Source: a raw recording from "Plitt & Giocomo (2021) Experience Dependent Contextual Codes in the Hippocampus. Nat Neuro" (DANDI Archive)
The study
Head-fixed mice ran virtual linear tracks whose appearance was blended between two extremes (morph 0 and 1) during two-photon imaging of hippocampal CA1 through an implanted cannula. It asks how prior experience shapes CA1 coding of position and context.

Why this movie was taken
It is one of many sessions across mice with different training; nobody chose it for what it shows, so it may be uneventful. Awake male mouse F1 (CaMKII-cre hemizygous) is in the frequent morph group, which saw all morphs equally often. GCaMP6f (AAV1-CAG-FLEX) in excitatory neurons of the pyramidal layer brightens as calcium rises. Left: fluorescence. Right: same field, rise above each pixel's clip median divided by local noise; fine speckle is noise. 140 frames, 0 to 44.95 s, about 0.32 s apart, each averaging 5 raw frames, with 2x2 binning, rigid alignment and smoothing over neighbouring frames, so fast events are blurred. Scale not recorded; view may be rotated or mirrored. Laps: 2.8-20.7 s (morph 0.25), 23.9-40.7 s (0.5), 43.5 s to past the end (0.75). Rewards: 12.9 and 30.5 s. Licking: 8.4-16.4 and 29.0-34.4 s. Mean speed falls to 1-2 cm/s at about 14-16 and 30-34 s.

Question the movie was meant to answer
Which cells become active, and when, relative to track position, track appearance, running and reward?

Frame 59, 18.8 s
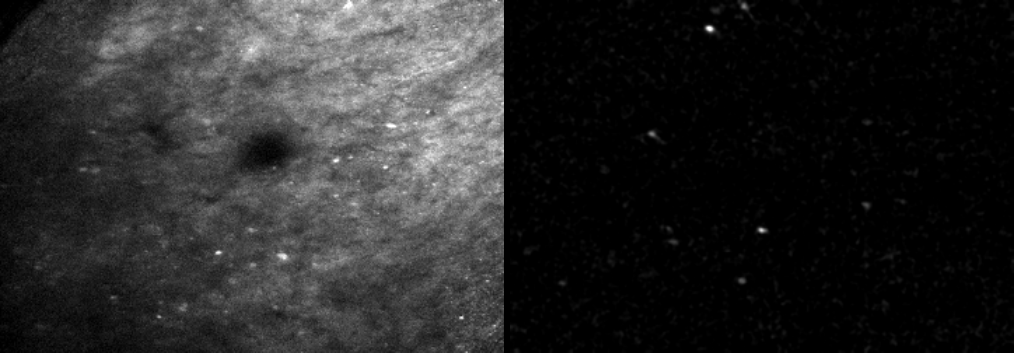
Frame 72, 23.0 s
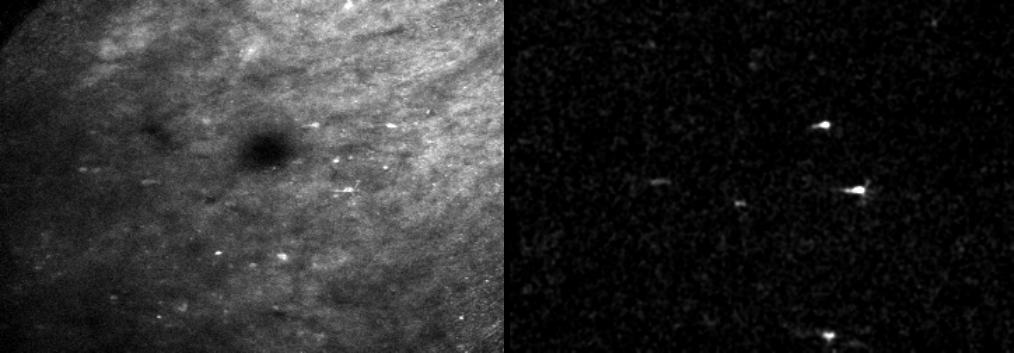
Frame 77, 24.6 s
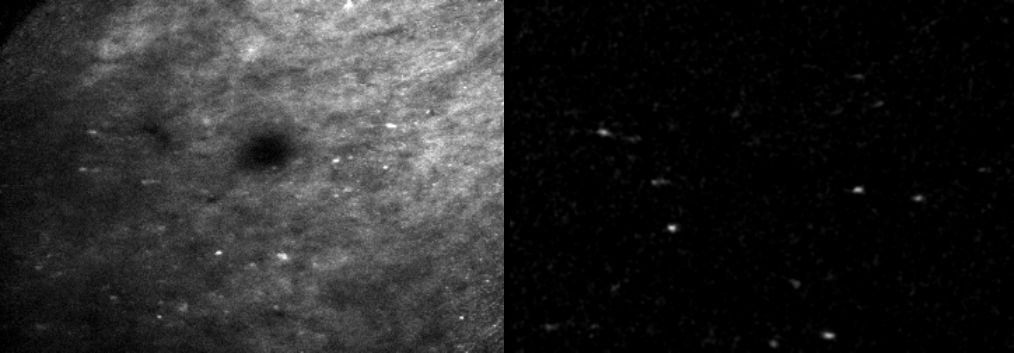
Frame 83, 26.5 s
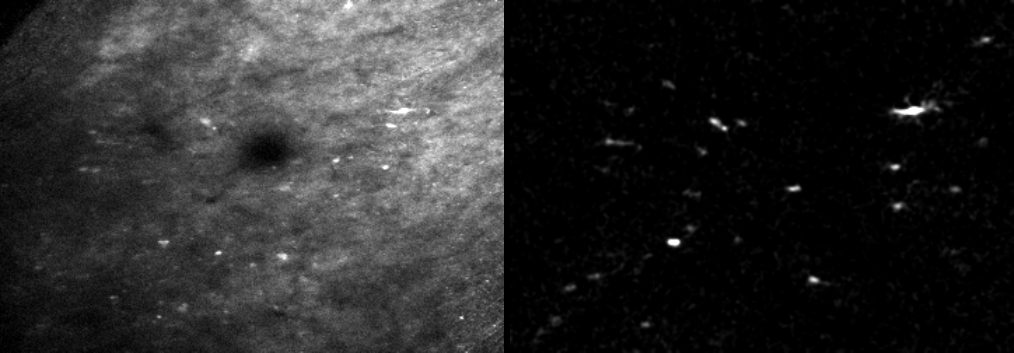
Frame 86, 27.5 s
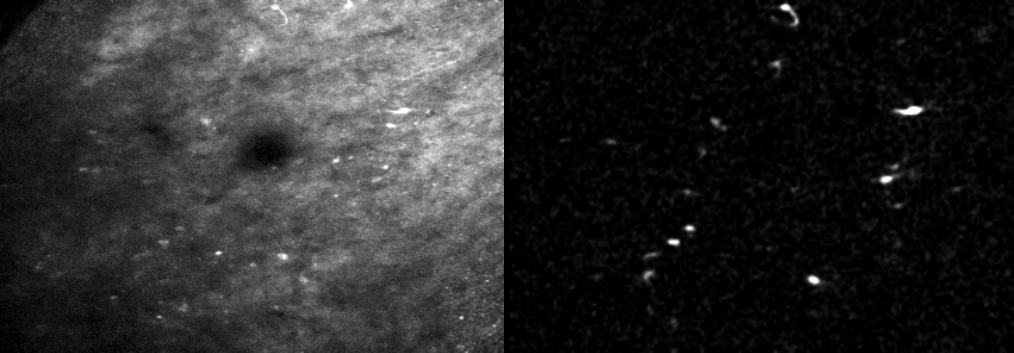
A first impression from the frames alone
Several cells seem to replay one loose series after each reward, displaced along the track with the reward. Seen: the gap-edge cell peaks at 14.6 and 33.6 s and the top cell at 18.4 and 35.6 s. A right-hand cell is bright at 17.8 s and reappears at the same place in the tissue at 36.5-37.2 s. The upper cell that lit near 20.4 s lights again near 37.2 s. The notes treat two of these as reward-following and the upper cell separately; the right-hand recurrence is new. For three cells the track position moves back by about 80, 105 and 120 cm between laps, and reward moved by about 76 cm. Order is only roughly kept, because the top and right-hand cells swap. Inference: part of CA1 may run on a frame anchored to reward, stopping or departure while other cells follow the track. Established: some CA1 cells in other studies follow reward location. Remapping between morphs could mimic it, and the matches were picked after the fact.

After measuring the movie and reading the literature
Few brain cells repeat after a moved reward
In a mouse's memory centre, 4 of 156 detected cells lit up strongly after the reward on two laps although the reward had moved by about 77 cm, but most cells did not repeat, and two laps with different scenery cannot show that the reward set their timing.

What cannot be tested comes first: these clips hold no second pair of rewarded laps, no stop without reward and no reward moved within one morph. Reward, licking, stopping and running off coincide on both laps, so their roles cannot be separated.

The first reader proposed that four CA1 cells repeat one loose series after two rewards 77 cm apart. The recurrences are real. The gap-edge cell peaks at 14.6 and 33.6 s, the top cell at 18.4 and 35.6 s, the right-hand cell at 17.8 and 36.9 s and the upper cell at 20.7 and 37.2 s. Each returns within about a pixel, stands at least 5 robust deviations above its surround in the raw panel, and motion is at most 0.1 px. But the right-hand and upper cells also fired at 29.1 and 27.2 s, before the second reward. Shifts were 79, 105, about 50 and 120 cm. The order agrees only at p 0.17, so no series is shown.

Are the matches luck? Four of 156 cells repeat strongly within 1.5 s after reward, against 0.5 expected from shuffled cells (p about 0.001) or 1.0 if cells remap independently (p 0.0007). False anchors in five other movies rarely did this (1 of 90). But that tolerance came from the cells themselves. At 1.3 s two match (p 0.10), at 0.7 s one (p 0.24), and scanning anchor times gives corrected p of 0.10 to 1. Of 17 cells bright after the first reward, nine were silent through the next lap.

The population is mixed. Sliding lap 72 back 77 cm gives r 0.30, against 0.12 at fixed position, but without the four cells both alignments are equally strong. Before the second reward fixed position fits better. Lap-start time also aligns above chance.

The morph change matters. In mouse R1, same-morph laps match by position (r 0.86), while morph 0 against 0.25 gives 0.11.

The source paper could not be opened. The idea is established: Sosa, Plitt and Giocomo (PMC12229899) report cells that keep their place relative to a moved reward beside track-locked cells, some following running speed; Qian and colleagues (PMC12229891) report space- and goal-referenced cells. What would be new is lap-by-lap updating across morphs, which two laps cannot establish.

My conclusion: real post-reward recurrences, clean in two cells and doubtful as reward-related in two, of a known kind and unknown cause. Many same-morph laps, with and without reward, would decide it.

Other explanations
1. Behaviour locking (stopping, licking, running off) rather than reward. For: the gap cell spans both stops (12.9-17.5 and 31.4-35.2 s); the top cell fires as running resumes. Against: nothing decisive; reward and stop coincide on both laps. About 35% as the account of the gap and top cells, included in the 50% above.
2. Chance matches among 156 cells. For: scan-corrected p 0.10-1.0, tolerance chosen afterwards, order p 0.17. Against: fixed-window p about 0.001 under two shuffles, rare false anchors (1 of 90), top cell silent otherwise. About 35% for the gap and top pair; likelier than not for the right and upper cells.
3. Remapping between morphs moving cells independently (a form of chance match, so part of rival 2). For: morphs differ, most cells do not repeat; R1 same-morph r 0.86 against 0.11 for morph 0 and 0.25, though that pair covers the whole track and has one unrewarded lap. Against: a shuffle simulating it gives p 0.0007 at 1.5 s but 0.24 at 0.7 s; the common 60-80 cm shift rests largely on the four cells.
4. Motion, vessel edge, display saturation or mis-identified cells. Against: 0.1 px shift, ring-corrected z at least 5, centroids within about 1 px. Below 3%, except the uncertain 29.1 s event.
5. Time or distance from lap start. For: start alignment gives r 0.105, z 2.6, above chance across the population (z 2.4 for the first 9 s). Against: no strong events match on it (0 against 1.2). About 10%.

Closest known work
Nearest: PMC12229899 (Sosa, Plitt & Giocomo 2025), passages opened. Same: CA1 two-photon imaging, 450 cm virtual track, shared authors; when reward moves, some cells keep their place relative to reward, including far beyond it, in sequences alongside track-locked cells, more of them after reward; some follow the running-speed profile. Differs: hidden reward zone moved in blocks, many laps, shuffles, omission trials; here two laps with different morphs. Left as new: only the possibility of updating from one lap to the next across a morph change, not established here.
PMC12229891 (Qian, Li & Magee 2025), passages opened. Same: 24.4% space-referenced, 30.7% goal-referenced and 44.9% intermediate cells after a reward switch, goal-referenced cells clustered after reward. Differs: treadmill belt, one switch, many laps.
PMC7023678 (Gauthier & Tank 2018, reward cells): not available; seen only as a citation in the Sosa paper.
PMC9636178 (reward expectation extinction in CA1): only the abstract opening seen.

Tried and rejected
Overlap of lap-active cells against independence: weak test, because choosing cells that fired at least once lowers the observed overlap. Cross-session matching with F1's other movie: images matched only at a wrap-around offset from the brightness gradient and show different vessel gaps, so cells were not matched. Pairing the 37.2 s upper cell with the brightest cell at 20 s: different cell. A blind position test: excluded as the reason for weak matches, because it finds the same-morph pairs in R1 (r 0.86, n 59) and R5 (r 0.70, n 15). In R1, reward-relative alignment of the approach is much weaker (r 0.16, z 2.5-2.6), against a reward frame before reward. Event-peak matching within 25 cm: no enrichment at fixed position (1 against 2.9) and a trend for reward-relative position (7 against 3.9, p 0.06); after reward 4 against 2.1, p 0.11. The 150-264 cm stretch fits no shift.
Averaging and excerpting: 5-frame averaging and 1-2-1 smoothing blur peaks by under a second and cannot create a second event; rises are present in the raw panel. The 45 s excerpt is the main limit, since it holds only two rewards. The clip was not chosen for this, but the cells were.

